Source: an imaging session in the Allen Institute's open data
# In a sprinting mouse, gaze changes which visual cortex cells answer a picture

Two neurons in this mouse's primary visual cortex prefer the same photograph, yet they favour different moments. One answers two-thirds of its flashes as the animal sets off running, and only a quarter five seconds later. Over the same time the other climbs from under half to about 70%. They look like cells that track the phase of a run, or the wait for a reward.

The main cause is simpler. When this mouse sets off, her eye jumps sideways and then creeps back, so the picture slides across her retina. At one end of the eye's range, the first cell answers 91% of flashes and the second 6%. At the other end the figures are 7% and 95%. More than half of the cells active enough to test depend on gaze, most of them far less steeply. Much of what looks like tuning to the stage of a run is probably ordinary vision through a moving eye.

## The circuit and the experiment

Excitatory neurons in layer 2/3 of primary visual cortex each respond to particular patterns in a small part of the visual field, their receptive field. They pass the result to higher visual areas. Local inhibitory cells keep their firing sparse and adjust it to the animal's state.

This Allen Institute session followed 245 such neurons, 175 µm deep in a patch about 350 by 400 µm, in a four-month-old female mouse. The cells made the calcium indicator GCaMP6f. A cell counts as active here when its fluorescence jumps by roughly 18% or more. Such transients probably mark bursts and miss many single spikes. The glow of the surrounding axons and dendrites, the neuropil, was removed from each cell's signal.

The mouse was head-fixed on a running disc. One of eight photographs flashed for 250 ms every 750 ms, and she earned water by licking when the picture changed. Licking early postponed the change, and about 4% of flashes were omitted. She had met these pictures in only two earlier sessions. Five minutes of grey screen came before and after the hour-long task, and a 30-second film, shown ten times, ended the session.

She caught 101 of 123 changes (82%) in the first 47 minutes of the task, then largely gave up, catching 7 of 59. All measurements below come from this one session, and other work is cited by name.

## 1. The mouse's habits set what the cortex saw

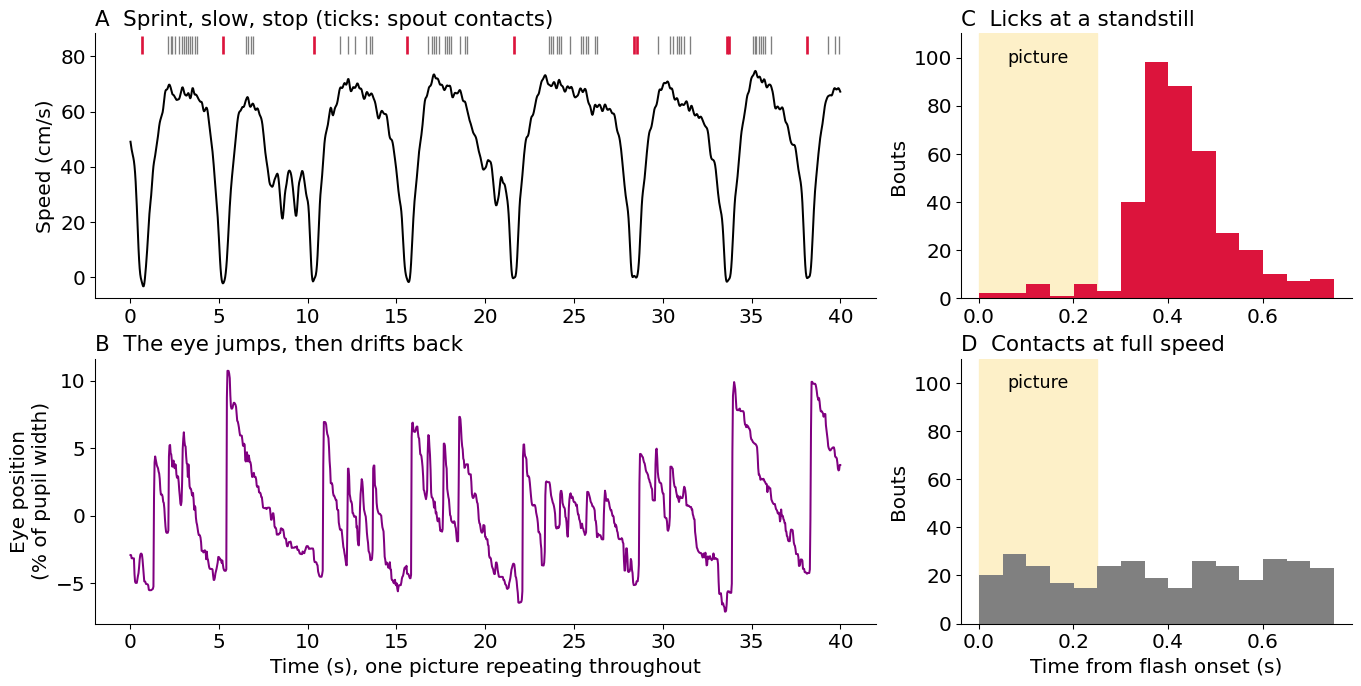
She covered 1.3 km during the task, in a repeating cycle: sprint, slow down, stop, lick, sprint again (panel A). A typical run lasted 5.8 s and a typical stop half a second. At 84% of starts the eye moved in the same horizontal direction, typically by 9% of the pupil's width. It then drifted back over several seconds, sometimes with further jumps (panel B).

The spout registered two kinds of contact. The 379 bouts that began at a standstill were answers to pictures: 88% came 0.3 to 0.6 s after a flash began (panel C). Another 333 began at full tilt, around 69 cm/s, and bore no relation to the flashes (panel D). These also occurred before the task started. My guess is that they were a by-product of sprinting, with tongue, chin or paw striking the spout.

The apparatus counted both kinds, and contacts made at speed ended 441 of the 781 aborted trials. Each abort postponed the change, so one picture could repeat for minutes, once for 275 flashes. The cortex therefore saw the same picture many times over, from a regularly shifting direction of gaze.

In other head-fixed mice, rapid eye movements accompany attempts to turn the head (Meyer, O'Keefe and Poort, 2020, Current Biology). A lopsided push at the start of each sprint could explain why this eye kept jumping the same way, though head force was not measured.

## 2. A few cells carry each picture, and they are scattered

The cells began responding about 80 ms after a picture appeared. Of the 245, 183 distinguished among the pictures, but a repeated flash activated only 3.6 cells on average, 1.5% of the population. The median selective cell answered just 4.5% of the flashes of its favourite picture, while the most dependable answered 89%. Twelve cells supplied half of all activity during the task.

Those few cells were informative. A single flash's activity identified the picture 88% of the time on held-out trials, against 12.5% by chance. During running the response came in two waves, one peaking at 110 to 150 ms and one near 340 ms, after the picture had gone. A third of the selective cells (63) peaked after the picture vanished. Selective responses to both onset and offset are known in this cell type (Garrett and colleagues, 2020, eLife).

Neighbours were barely more alike than distant cells. Picture preferences correlated at 0.03 for cells 15 to 50 µm apart and 0.01 beyond 200 µm, a difference that shuffled positions could nearly match (p = 0.06). Flash-to-flash fluctuations were also about equally weakly shared at the two distances (0.006 and 0.005). Cells with the same favourite picture fluctuated together more than other pairs (0.013 against 0.004). This needs no special wiring: such cells fire on the same flashes, so a single shared swing in excitability would give a similar ratio.

## 3. Gaze selects among cells that prefer the same picture

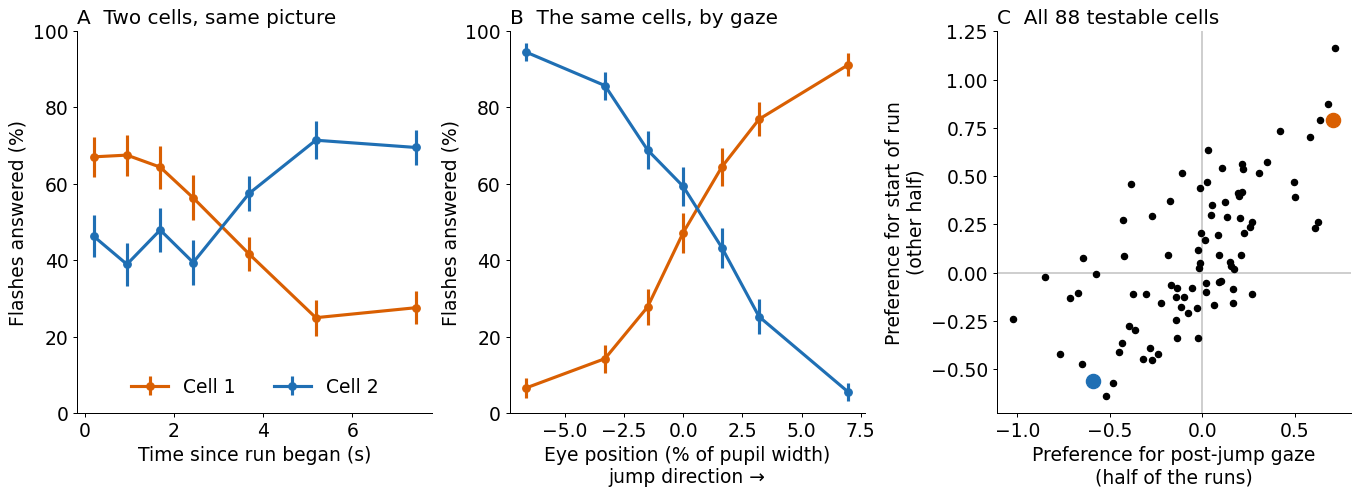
Eighty-eight selective cells fired often enough to be followed through the running cycle. Twenty answered their picture more strongly early in a run, and nine more strongly late. All 29 kept their preference around brief, unrewarded stops, so neither water nor a change of picture was needed.

Panel A shows the two cells from the opening, which are among the clearest cases. Panel B shows how much more sharply they separate by eye position. Across the 88 cells, gaze preference in half of the runs predicted early or late preference in the other half (rank correlation 0.69, panel C). Eye position accounted for about two-thirds of the early-versus-late difference.

Horizontal gaze influenced 47 of the 88 cells after allowing for speed, pupil size, brain movement and time in the run. Eighteen favoured the position just after the jump and 29 the opposite side. On the same footing, speed influenced 19 cells, pupil size five, and time in the run only three. On held-out flashes during running, the average cell answered 27% of the time with the eye in its favoured quarter of positions and 8% in the opposite quarter. Cells sharing a picture fluctuated together if they favoured the same side (correlation 0.11) and against each other if they favoured opposite sides (−0.05).

Gaze predicted 8% of the flash-to-flash variation in the average cell's response and 61% in the best case. Speed and brain movement each predicted about 2%, and pupil size 1%. Most variation in most cells thus remains unexplained, but gaze was the best of these predictors.

The likely mechanism is that a small turn of the eye carries an edge or patch of the photograph into one receptive field and out of another. Two observations support this. The preferred direction held when the mouse was not running, in 19 of 23 cells that could be checked. And among eight cells sensitive to gaze for two different pictures, four reversed their preferred direction between pictures. A fixed eye-position signal or a focus artefact should not reverse, whereas a receptive field sampling two scenes should do so about half the time. Eight cells are few, however, and receptive fields were not mapped.

Running also had an effect of its own. A repeated flash activated 2.9 cells at rest and 3.5 during steady running. The clearest difference was in the first wave, where it survived allowing for gaze, pupil size and time in the session. At rest the two waves merged into one slower hump, peaking near 250 ms.

## 4. A change boosts the first wave, but long repetition wears little away

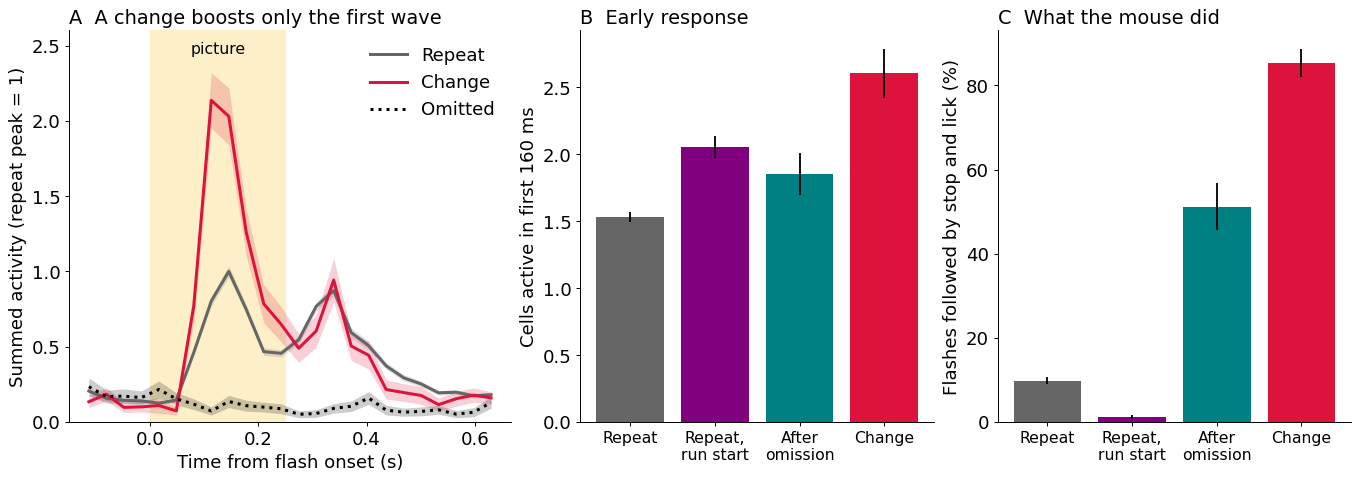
When the picture changed during running, summed activity in the first 160 ms doubled relative to the preceding flash. The number of cells active in that time rose from 1.4 to 2.6, and the neuropil response doubled too. The second wave gained nothing, with 1.8 cells after a change and 2.0 before it (panel A). On the 35 changes that found the mouse at rest, the early boost was smaller (1.5 cells against 1.0), though 30 of these came after she had given up.

The usual explanation is adaptation: synapses carrying the repeated picture weaken, and a new picture arrives through rested ones. A model built on such synapses reproduces much of the neural activity and behaviour in this task (Hu and colleagues, 2021, PLoS Computational Biology). As in that model, omissions evoked nothing here. No cell reliably increased its firing when an expected flash failed to come.

The unusually long series of repeats show that the loss of response soon levels off. Across 27 long series, flashes 6 to 19 after the change activated 3.7 cells, and flashes from the 30th onward 3.5. Recruitment during running grew in the three longest series but fell in the fourth, and single cells showed steady trends little more often than chance. Sensitisation exists in this layer (Heintz and colleagues, 2022, Nature Communications), but this session gives no consistent sign of it. One guess is that the drifting eye sustains the response by handing the picture to rested inputs.

## 5. The size of the response alone does not decide the lick

On successful trials, the cortical response peaked at about the time the mouse began to brake. She had halved her speed by about 200 ms, and her tongue reached the spout at a median of 380 ms. The first wave is early enough to contribute to the decision. The second arrives when she has almost stopped.

If she simply licked whenever this population responded strongly, response size and licking should rise together. Panels B and C show that they do only in part. While she was engaged, an ordinary repeat activated 1.5 cells early and drew a stop and lick 10% of the time. For a change the figures were 2.6 cells and 85%. The flash after an omission activated 1.9 cells and fooled her 51% of the time, an error that the adaptation model also makes. The first flash of a new run activated 2.1 cells and drew a lick just 1% of the time.

Those averages hide how much her stage in the running cycle mattered. Below 50 cm/s, the flash after an omission fooled her 87% of the time, and at higher speeds only 10%, although it activated a similar number of early cells (1.6 and 1.8). Licks to ordinary repeats likewise fell from 16% to 1%, and to real changes from 91% to 62%.

Setting off brought a surge of its own. Over both waves, the first flash of a run recruited as many cells as a real change (4.9 against 4.8), but the summed activity of its first wave was only about two-thirds as large. She had also just stopped and usually licked, and at that moment even the flash after an omission never fooled her (0 of 11). A mouse that has just launched a sprint may simply be unwilling to stop again.

Hits were preceded by more early active cells than misses (2.8 against 1.6), but this mostly reflected circumstances. Misses clustered late in the session and at rest: she caught only 2 of the 35 changes that arrived while she stood still. With picture, running and time in the session accounted for, the gap shrank to 0.3 ± 0.3 cells. Other ways of counting active cells kept nearly half their gap, so a link to choice remains possible. On changes missed while running, the cells still identified the new picture 92% of the time, against 94% on hits.

False alarms were foreshadowed mainly by her own behaviour. Speed, time in the run, pupil and gaze picked out the flashes she would wrongly answer with a score of 0.77, where 0.5 is chance and 1 is perfect. Speed alone did as well. The cells' activity before the flash added nothing, and their first wave raised the score only to about 0.8. These cells mainly report the picture, and the readiness to act on it seems to be set elsewhere.

## 6. The circuit was almost silent before the task, but not after

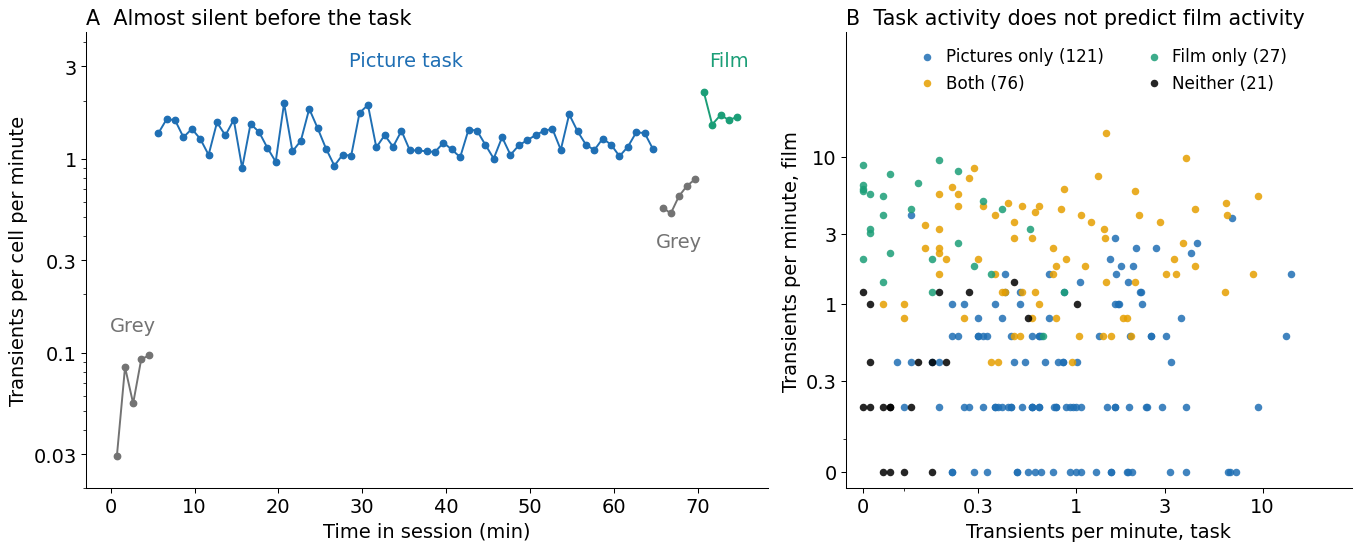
During the opening grey screen the mouse ran at an average of 56 cm/s, yet 216 of the 245 cells produced no transient at all. The population averaged 0.07 transients per cell per minute, against 1.3 during the task (panel A). Hard running alone did almost nothing to make these cells burst.

In front of the same grey screen an hour later, the rate was 0.65, nine times higher, and 111 cells took part instead of 29. Five cells supplied about 40% of these transients, and the rate in the rest rose sixfold. Speed does not explain this, since at matched speeds the rates were 0.07 and 0.62. Improved visibility of the cells is also unlikely, because they were at least as active in the task's first five minutes as in its last (1.5 against 1.2).

Activity during omitted flashes suggests when the shift happened. It stayed between 0.2 and 0.3 transients per cell per minute for three-quarters of the task, then rose to 0.66 in the last quarter, roughly when the mouse gave up. Her pupil widened gradually over the session and was 39% wider in the second grey period than in the first, which argues against drowsiness.

My guess is that a slow change in neuromodulation or inhibition, as thirst and engagement faded, let the cells fire more freely without a picture. An after-effect of an hour of pictures is equally possible. There was no clear sign of replay: in the later grey period, cells sharing a favourite picture were not reliably more often active together (correlation 0.011, against 0.004 by chance, p = 0.06).

## 7. Many cells that ignore the pictures respond to the film

The transients of 48 cells showed neither a picture preference nor timing to the flashes. The film drove 27 of these cells at repeatable moments, raising their rate from 0.19 to 4.2 transients per minute. That share is probably inflated, because a cell quiet in the task was more likely to be found if it fired in the film.

More generally, a cell's activity in the task said nothing about its activity in the film (rank correlation −0.08, panel B), although each was consistent within itself (0.84 and 0.76). The twelve cells that supplied 51% of task activity supplied 5% of film activity, just their share by number. Being a highly active cell here depends on what is on the screen.

Only 21 cells, 9% of the population, gave no reliable transients to anything shown. They were as bright as the rest and their largest transients were nearly as big, but they produced a median of only eight in 75 minutes. They may be narrowly tuned to something that never appeared, or respond too weakly to be counted. The true silent fraction is probably larger, because cells that never fire are hard to find in such recordings.

## How far this reaches

This is one plane in one mouse with unusual habits, and it cannot show what two earlier days with these pictures had changed. No inhibitory cells were recorded and nothing was manipulated, so the mechanisms are inferences. Responses also drifted over the hour: of 79 well-sampled cells, 16 weakened and six strengthened, perhaps partly through a shift in focus.

The firmest result is that a habit of the legs came with a habit of the eye, and the eye's position explained most of the cells' preference for early or late in a run. The mouse nevertheless seldom mistook a shifted view of the old picture for a new one, so the circuits reading these cells probably tolerate a changing set of active neurons.

